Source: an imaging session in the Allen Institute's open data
# After the picture has gone: visual cortex cells that fire in the gap, unless the mouse stops to lick

In this patch of mouse primary visual cortex, about as many excitatory cells fire after a repeated picture disappears as while it is on the screen. They are selective, so their activity in the grey gap between flashes tells which picture has just been shown. That looks like a memory, and the mouse was doing a task that needs one.

Two observations complicate that reading. The later gap responses nearly vanish when the mouse brakes and licks, and they vary with where its eye is pointing. The gap activity here behaves like a sensory after-response that the animal's state turns up or down. Its strongest instance belongs to a picture whose arrival the mouse almost never reported, and whose replacement it almost always did.

## The circuit and the experiment

Layer 2/3 of primary visual cortex receives input from layer 4, mixes it with local excitation, inhibition and feedback, and sends the result to other cortical areas. Its pyramidal cells fire sparsely. Here 69 excitatory cells, 175 µm deep in a 146-day-old male mouse, were imaged 31 times a second with the calcium indicator GCaMP6f. Response sizes are percentage changes in fluorescence.

For an hour, a natural image flashed for 250 ms, followed by 500 ms of grey. It repeated until another of eight images replaced it, and licking at that change earned water. The mouse knew these images from 21 earlier sessions. This was, however, its first session with omissions, in which 184 scheduled flashes were left out.

The mouse ran for 93% of the task, at a median of 39 cm/s, and stopped mainly to lick. It earned water on 168 of 285 changes and licked just too late on 38 more. Both count as responses below. It licked on only 1 of 42 sham changes.

A trace of screen light reached the microscope and confirmed the logged flash times to about one frame. That light was subtracted from each cell along with the neuropil, the surrounding mesh of axons and dendrites. All measurements come from this one session, and other work is named where it is used.

## 1. About half of the responsive cells peak after the image ends

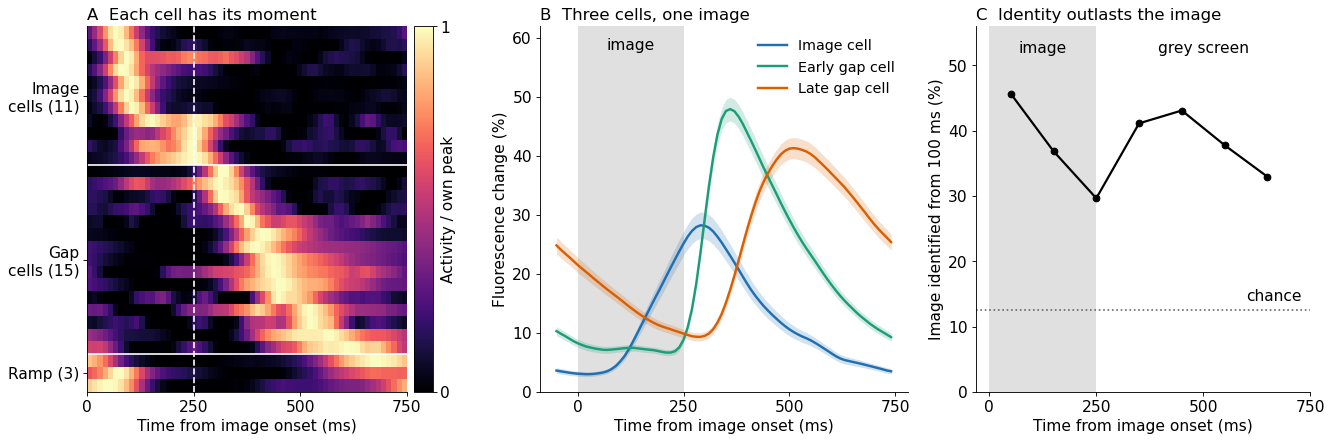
Twenty-nine of the 69 cells (42%) followed the flashes with a repeatable response of at least 2%, although eight of the weaker ones may be dendrites. Panel A shows each cell's response to its best image, with the indicator's slow decay removed.

Eleven **image cells** peaked during the flash, seven of them only 60–90 ms after onset. Fifteen **gap cells** peaked after it. Four of these were early, at 60–90 ms after the image ended, and eleven were late, at 125–375 ms. Three **ramp cells** built up toward the next flash. The groups are convenient divisions of a nearly continuous sequence, and stricter criteria leave about ten image cells and ten gap cells.

Gap responses are not just weak signals. Of the twelve strongest cells, with responses of 10–51%, three were image cells, six were gap cells and three were ramp cells. Ten of the twelve kept their peak time to within one frame between the two halves of the hour. A single picture could set off a fixed sequence, with three cells most active at about 250, 310 and 405 ms after its onset (panel B shows their slower fluorescence).

Tuning was narrow. In 17 of the 26 image and gap cells, the second-best image evoked less than half the best response. Between them the gap cells preferred seven of the eight images. Some other cells probably just lacked a suitable picture: of ten cells driven strongly by a film after the task, five were outside the responsive 29.

The population therefore identified the image well into the gap (panel C, in 100 ms steps). On held-out trials, a quarter second of activity named the image correctly 61% of the time during the flash, helped by carry-over from the previous gap. It scored 50% in mid-gap and 47% just before the next flash, or about 35% with a stricter allowance for the indicator's afterglow. Chance is 12.5%, and running, pupil, gaze and brain motion together gave 18%. Five late gap cells alone reached 44% in mid-gap, against 28% for the other 64 cells.

Omissions showed how long this trace lasts. Gap cells did not fire afresh for the missing picture, and accuracy sank to 15% by 1–1.25 s after the last real image ended. They echo what was shown, with no sign of predicting what is due.

Offset responses have been noted in this task before (Garrett et al., 2020, eLife), and brief flashes can evoke a delayed, orientation-selective depolarisation in mouse visual cortex (Funayama et al., 2015, PLoS Biology). The early gap cells probably treat the return to grey as a new stimulus, since they follow offset with the same delay that fast image cells follow onset. The late cells may rebound from inhibition, although only two of the five strongest dimmed measurably during their image. They might instead be driven through recurrent connections, as proposed for auditory offset responses (Bondanelli et al., 2021, eLife).

## 2. Late gap cells fall nearly silent when the mouse stops to lick

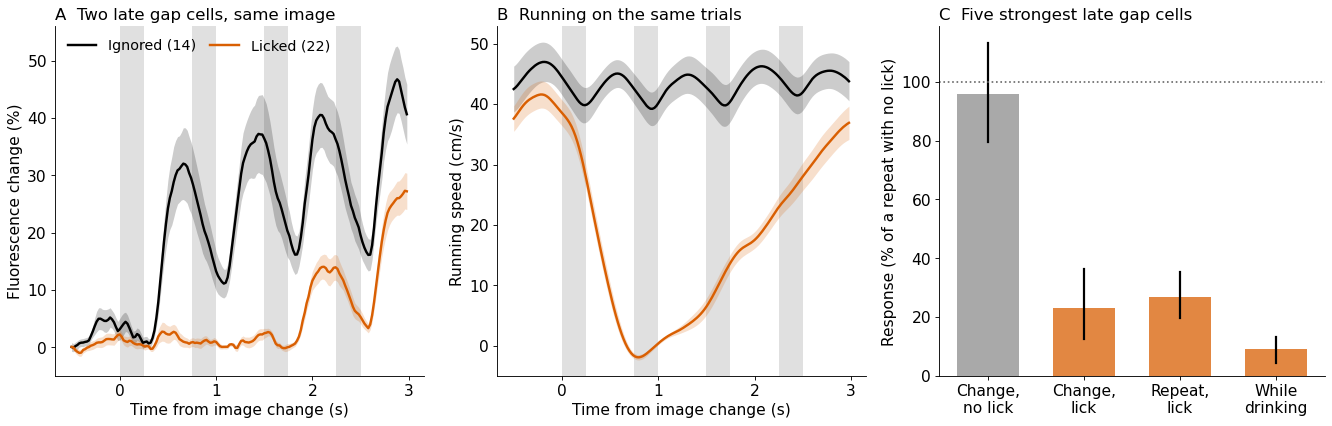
One image provided a natural experiment, because the mouse licked at 22 of its arrivals and ignored 14. Two late gap cells preferred it. When the mouse ran on, they gave 106% of their usual response, meaning their response to a repeat with no lick. When it stopped and licked, they gave 8% (panels A and B; p < 0.001). Prior running speed, pupil size and time in the session did not explain the difference.

Together, the five strongest late gap cells gave 23% of their usual response on licked changes (95% interval 13–36%), although one kept about half. On ignored changes they gave 96% (panel C). Neither a change nor a reward was needed. A mistaken lick at a repeated image cut the response to 27%. During drinking it fell to 9%, and it was fully back by the fourth flash, a little over two seconds after the change. Four cells supply most of this evidence, because the fifth preferred an image that rarely drew a lick.

The suppression came before the lick. Braking began about 200 ms after image onset, and the median first lick came at 560 ms. On trials with later licks, activity at 330–500 ms was already down to 31%. The effect remained when the eye stayed still (24%), and brain movement changed resting brightness far too little to explain it.

Other cells were affected unequally. During drinking, the three strongest image cells kept all, two thirds and almost none of their response. The strongest early gap cell kept more than half, and the ramp cells a fifth or less.

Running is known to raise the gain of pyramidal cells, although simple disinhibition does not fully account for it (Pakan et al., 2016, eLife). Speed mattered here too. Even with no lick, three of the five late gap cells, including both in panel A, gave only 50–60% of their usual response when the mouse slowed to 15–30 cm/s. The other two did not weaken. The silence during a stop may thus be partly the bottom of a graded dependence on running. My guess is that late responses need a running-related drive that is withdrawn as the mouse brakes. This mouse almost never stood still without licking, so braking, deciding and preparing to lick cannot be separated.

## 3. Image cells adapt, while late gap cells mostly only appear to sensitise

Ten of the eleven image cells responded more to the first flash of their image than to later repeats, by a median factor of 1.6. The three strongest were at their steady level by the third flash. The strongest early gap cell behaved similarly, with a first response 2.9 times its steady one. Such adaptation is standard in this task, and depressing synapses could produce it (Hu et al., 2021, PLoS Computational Biology).

Late gap cells seemed to do the opposite. Nine of eleven responded less to the first flash, with a median of 0.54 times the steady response. Visual cortex does contain both depressing and sensitising pyramidal cells (Heintz et al., 2022, Nature Communications), so these could easily be taken for the sensitising kind.

But the first flash is also when the mouse stops. The three strong late cells whose images were often ignored responded on those changes at essentially full size from the start. Their apparent build-up over repeats is largely recovery from the mouse's own action. Some true history dependence may remain: two of them gave only 55% after an omission, on 13 trials with no lick, and a fourth cell was weak on its three ignored changes.

## 4. The mouse ignores an image that its cortex clearly registers

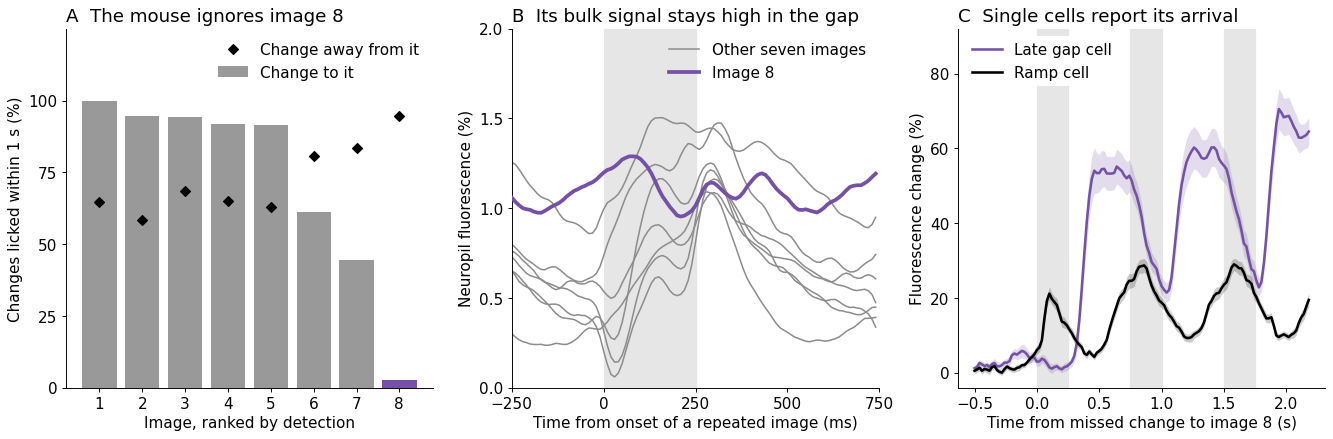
Detection depended heavily on which picture arrived. Five images drew a lick on 91–100% of changes, and two others on 61% and 44%. The last, called image 8 here, drew a lick on **1 of 36** (panel A). The mouse ran through its arrival almost without slowing, yet licked on 34 of 36 changes away from it. The same pair of pictures could thus be easy in one order and nearly always missed in the other. Asymmetries are known in this task (Hu et al., 2021), and this one is almost total.

Mistaken licks followed the same ranking, from about 1% of repeats for image 8 to 6–12% for the three easiest images (rank correlation 0.98). Each picture seems to have had its own power to trigger a lick, whether or not it was new.

The neuropil, a rough measure of summed local activity, gives only a weak lead. Just after a repeated flash it had risen by 0.45–0.82% for the other images and by only 0.02% for image 8. This rise tracked detection (correlation 0.96, but about 0.5 while the image was still on). Yet the signal for image 8 was flat rather than weak (panel B). It stayed high through the gap, and just after the flash it stood 1.1% above rest, within the 1.0–1.4% of the other images.

First-flash responses, which should matter most, tracked detection only loosely (0.6, across just eight images). In the 200 ms before braking would begin, image 8 raised the neuropil by 0.7%, as much as a picture that was detected 94% of the time.

Single cells reported image 8 both early and late (panel C). One ramp cell answered its arrival about 75 ms after onset, with a rise of 14%. The field's strongest gap cell followed, rising by a median of 59%. The population's gap activity identified image 8 on 30 of its 36 arrivals, and mistook other images for it on fewer than 1% of flashes.

The information was therefore present in visual cortex and did not trigger a lick. One guess is that the decision depends on a prompt surge of activity, summed over far more cortex than this patch. A gap response that peaks at 400 ms comes too late, since on detected changes the mouse is already braking at 200 ms. It could help only at the next flash, and changes away from image 8 were indeed easy. The two intermediate images drew a lick on 9 of 10 arrivals after image 8, against 29 of 62 after other pictures.

## 5. Ramp cells run on through the mouse's first omissions

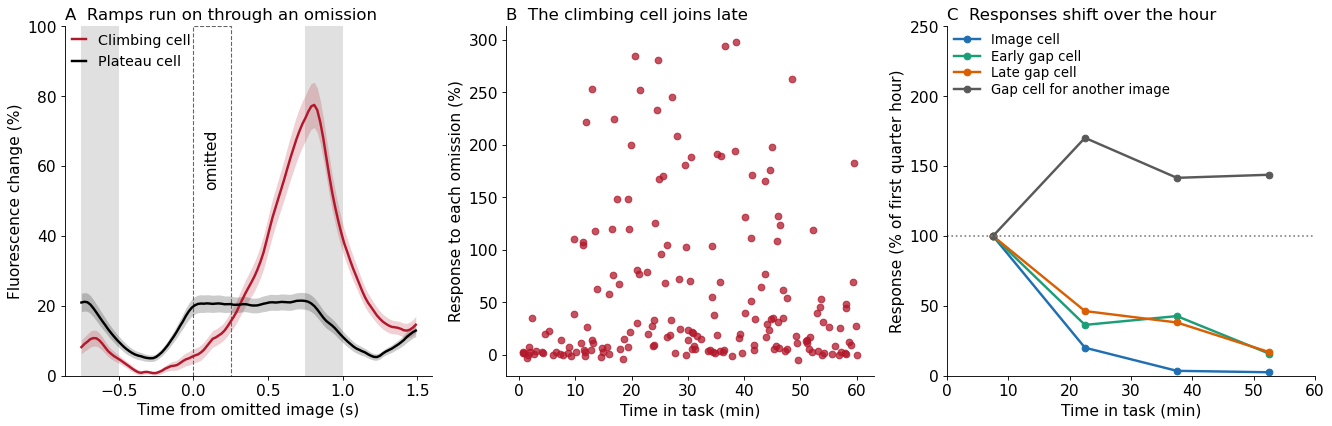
The three ramp cells became active late in the gap, two of them after any of the eight images and the third after only about half. The next flash shut them down within about 150 ms. When that flash was omitted, the first two held a plateau. The third kept climbing, to an average of 79%, until a real image arrived (panel A). It exceeded 50% on 63 of 184 omissions, compared with under 2% of ordinary repeats.

This climbing cell gave no such response to the first 23 omissions of the mouse's life. It began about ten minutes into the task and then responded to 39% of the rest (panel B), whichever way the eye pointed. That is the wrong order for a surprise signal, which should be strongest at first. It need not be learning either. The cell's ordinary ramps grew about fivefold too. It was also strongly active for 18% of a long grey period after the task, when the pupil was much wider, against 3% before. It seems to have become more excitable, or better focused, in general.

VIP interneurons ramp in a similar way with familiar images, whereas such ramps are rare in excitatory cells (Garrett et al., 2020). Electrical recordings likewise show visual cortical firing running on through omissions without a time-locked error response (Nitzan and Buzsáki, 2025, Science Advances). The simplest mechanism is that each flash inhibits these cells and grey releases them.

The mouse licked during none of 119 omissions that found it waiting. It did lick at 44% of the flashes that followed an omission, against 5% of ordinary repeats. Once again the picture mattered: 59 of 97 for the five easy images, but 1 of 38 for the three hard ones.

## 6. Responses shift greatly over the hour

Among the twelve strongest cells, the median response in the last quarter hour was 52% of that in the first. Six declined reliably after allowing for running, pupil and gaze, and two grew. The three cells that formed the sequence for one picture fell to 3%, 16% and 17% (panel C above). Much of their loss had occurred by the second quarter hour, when running speed and pupil size were unchanged and performance was as good as before.

The eye, however, had settled into a new position by then. All five strong late gap cells varied with horizontal gaze, by factors of 1.4 to 8, as expected of responses tied to a spot on the retina. The shift accounts for the early rise of the fourth cell in panel C. With gaze matched, though, the other three still fell to 5–17%.

Some of the change is probably optical. The field slid sideways by about two cell widths, and changes in response correlated with changes in resting brightness (0.69), as a drift in focus would predict.

Focus is unlikely to explain everything. One cell lost four fifths of its response by the second quarter hour while its resting brightness changed by 2%. Over the same period, the early gap cell kept 77% of its first-flash response but only 36% of its response to repeats, whereas defocus should shrink both alike. Slow habituation to repetition may continue within a session, even for pictures known from 21 earlier ones.

## 7. The cells share little of their flash-to-flash variability

With the image, behaviour, slow trends and neuropil accounted for, the average correlation between two cells was 0.001, or about 0.01 with the neuropil's shared signal left in. The largest shared pattern held 2.6% of the variance, against 1.9% in shuffled data. Measurement noise in the many quiet cells makes these underestimates.

Even the three strong cells that fired in sequence for one picture were nearly independent, with correlations from −0.10 to 0.15. A large response in one did not usefully predict a large response in the next. They may receive parallel inputs with different delays, although a chain running through large groups of cells could look the same.

The clearest exception was the plateau ramp cell that answered image 8. During repeats of that image it fluctuated with the other plateau cell, a near neighbour (about 0.4, against a chance limit near 0.14). It also fluctuated with the gap cell for image 8 (about 0.3), which lay about half the field away. These pairs may share a source of inhibition or disinhibition.

## What this suggests about the circuit

This patch of layer 2/3 answers a familiar picture in two stages. A fast, selective, adapting response marks its arrival. A slower response in different cells, also selective, carries its identity across the gap while the mouse keeps running.

The session does not show whether the mouse uses the second stage as a memory. The trace is present during the waiting periods when a memory is needed, and erasing it after a decision would cost nothing. Mistaken licks soar after an omission, when it has faded, but recovery from adaptation predicts that too. The trace also varies with speed and gaze, and the mouse's errors depended mostly on which picture arrived. Silencing the cortex only during the gaps would test its role, and a mouse that stops without licking would show what shuts it off.

